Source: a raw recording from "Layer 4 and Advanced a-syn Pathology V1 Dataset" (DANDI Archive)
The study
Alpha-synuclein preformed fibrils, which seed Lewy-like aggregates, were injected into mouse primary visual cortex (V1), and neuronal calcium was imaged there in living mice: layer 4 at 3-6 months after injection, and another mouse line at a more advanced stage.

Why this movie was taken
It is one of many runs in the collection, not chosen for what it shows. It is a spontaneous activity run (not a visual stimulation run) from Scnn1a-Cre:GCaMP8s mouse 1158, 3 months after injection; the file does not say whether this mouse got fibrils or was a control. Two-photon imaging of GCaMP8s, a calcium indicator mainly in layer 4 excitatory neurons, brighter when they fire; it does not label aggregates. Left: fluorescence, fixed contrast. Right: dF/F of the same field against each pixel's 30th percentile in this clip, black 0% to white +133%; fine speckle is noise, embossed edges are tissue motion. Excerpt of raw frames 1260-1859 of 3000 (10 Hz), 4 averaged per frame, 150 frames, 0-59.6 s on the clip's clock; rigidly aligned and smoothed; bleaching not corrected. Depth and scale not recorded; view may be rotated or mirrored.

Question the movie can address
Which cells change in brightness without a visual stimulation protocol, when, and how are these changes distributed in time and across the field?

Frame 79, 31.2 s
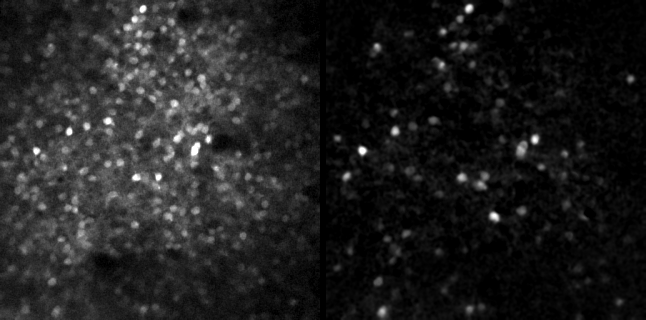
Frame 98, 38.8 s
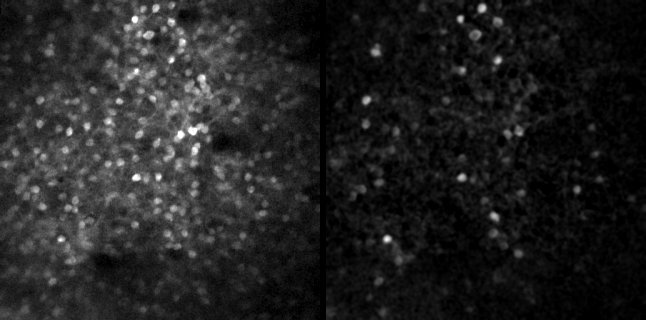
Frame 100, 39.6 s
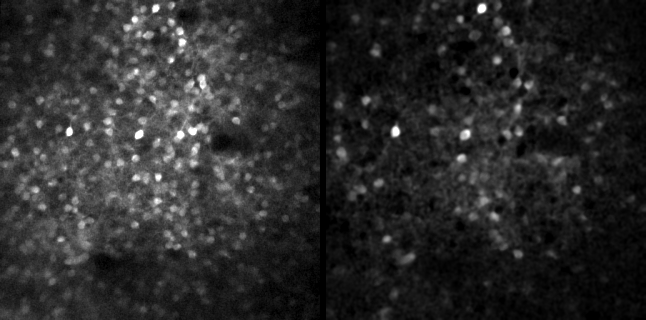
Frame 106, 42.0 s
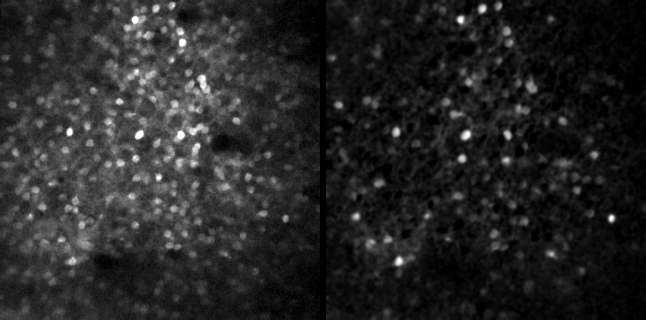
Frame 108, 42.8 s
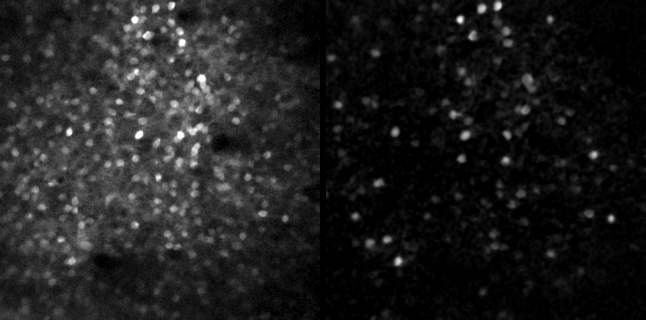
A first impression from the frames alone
Tissue movement tends to follow the lulls, as neurons re-engage. Embossed or streaked texture appears at 28.8, 37.2, 49.2-51.2 and 59.6 s, shortly after the troughs near 27, 36, 48 and 56-58 s, while recruitment resumes. The lulls themselves look still. Inference: the animal may move or become aroused as each lull ends, tying the irregular cycle to behavioural state. The notes treated the embossing only as a nuisance. Movement at other times, and motion-produced false activity, are the main cautions.

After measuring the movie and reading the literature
"Movement after lulls" is largely a display artefact
The streaky texture that seems to appear after quiet spells is largely a display effect: it rises after 42 of 46 dips in the panel as shown but after only 27 of 46 once the cut-to-black is removed, and measured tissue movement rises after 24 of 46, no more than chance.

The tests the idea most needs could not be run: there is no pupil, running or face record, and only 60 s excerpts averaged to 2.5 frames per second were available, not the full runs. Arousal is therefore untested. What could be tested is whether tissue moves more after lulls, and that was not supported.

The question is whether this mouse's brain shifts each time layer 4 activity recovers from a lull. The right panel does show still-looking troughs followed by embossed texture, and the troughs are real whole-field dips, with neuropil at 0.83 of mid level.

The stillness is largely made by the display. The panel cannot show values below baseline, so when fluorescence sinks even the edges of misplaced tissue go black. Over 46 troughs in five clips (three mice), embossing as shown rises after the trough in 42; without clipping, in 27 (p=0.30). Tissue movement rises in 24, and exceeds its level before the trough in only 14. Scaling lull frames up brings texture out; scaling later frames down removes it. Embossing also reports offset left by whole-pixel alignment (r=0.73), hardly movement (0.05). Conversion of the raw data, namely rigid whole-pixel alignment, a clip-wide percentile baseline and clipping at zero, could thus produce the appearance; four-frame averaging also hides motion faster than 0.4 s.

Of the four named lulls, one (27 s) was still and then shifted 1.3 px at 29.2 s. The other three held more movement than their aftermath (0.42 vs 0.29, 0.33 vs 0.28, 0.46 vs 0.31 px per frame).

Several measurements go against this reading. Around 48 s unclipped embossing is lower in the lull window (2.6 vs 3.3). In the main clip movement rises from trough to aftermath in 6 of 8 cases, and its after-trough level is close to significance (p=0.065). In this mouse's second spontaneous clip unclipped embossing rises in 6 of 6, but movement in 2 of 6. The event test is weak in the main clip alone: even jumps added after every trough gave p of 0.10-0.41. An occasional link, or one peculiar to this mouse, is not excluded.

The reverse order, movement leading into dips, is a lead only: favoured when aligned to troughs and in main at one threshold (p=0.043), but absent in this mouse's pooled onsets (9 of 21 fall). Axial shift is not supported by template match but cannot be ruled out.

Motion confounds in V1 imaging are known (PMC7318612). I conclude that the sequence is mainly a display artefact plus one real case.

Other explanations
1) The animal moves or rouses as each lull ends (the finding): about 7%. For: 27->29 s; main 6 of 8 troughs with more step after than at the minimum, after-level p=0.065. Against: 24 of 46 pooled; 14 of 46 after>before. Arousal untested: no pupil, running or face data in the record.
2) Reverse order, movement precedes or starts dips: about 12%. For: pooled after>before in only 14 of 46, p=0.011; mouse 1158 spontaneous clips, before-minimum step 0.414, p<0.001 (14 troughs); main, onsets >0.6 px: brightness -0.026, p=0.043, 6 of 10 fall; mouse 1001, >0.9 px, later window -0.088, p=0.025, 5 events. Against: post hoc among many tests; mouse 1158 pooled onsets -0.001, p=0.51, 9 of 21 fall; three of four other clips rise at >0.6 px onsets or are null, and mouse 1780 goes the other way (p_low 0.995); main itself has after>before in 5 of 8.
3) Axial shift produces dips: about 10%. For: cells and neuropil dim together. Against: template match not worse in lulls (main 0.981 vs 0.972; other6 0.971 vs 0.973). No structural channel, so not directly testable.
4) Noise or splicing: unlikely; no repeated frames, 0.1% saturated.

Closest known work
Nearest opened: PMC7318612 (passages): z-motion during locomotion in mouse V1 gives false fluorescence changes. Same: motion confounding V1 two-photon signals. Differs: axial motion of boutons with a structural channel; here lateral residue plus display clipping. Nothing biological is left as new; only a note on reading this dataset's clips.
PMC8643497 (passages): awake S1, 9 months after striatal fibrils, filmed whisking vs stationary epochs. Same: fibril model and state-split activity. Differs: layer 2/3 S1; no lull-movement order in the passages read.
PMC10089924 (passages): mouse visual cortex, movement-onset averages with wheel and pupil. Same: the test this idea needs. Differs: astrocytes, arousal, not tissue shift.
PMC5883328 (not opened; listing): running and pupil vs V1 potential by voltage imaging.

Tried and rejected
Edge-row search for alignment fill: nothing. Position by simple rounding: spurious 5 px wraps; replaced by continuity decoding and cross-checked with a measure needing no whole-pixel decoding, which agreed (after>before 14 of 46). Cross-correlation of step and brightness: no common lag across clips. Lull definitions varied (minima, start, end; 20th and 30th percentile): after never exceeded before in any pooled set. Dropping rec_16238721 (mouse 1001), the clip most opposed: step after>at 21-22 of 36, after>before 14 of 36. Could not run: full 300 s runs, raw 10 Hz frames, behaviour video, single-cell axial stability. rec_16239211 not opened.

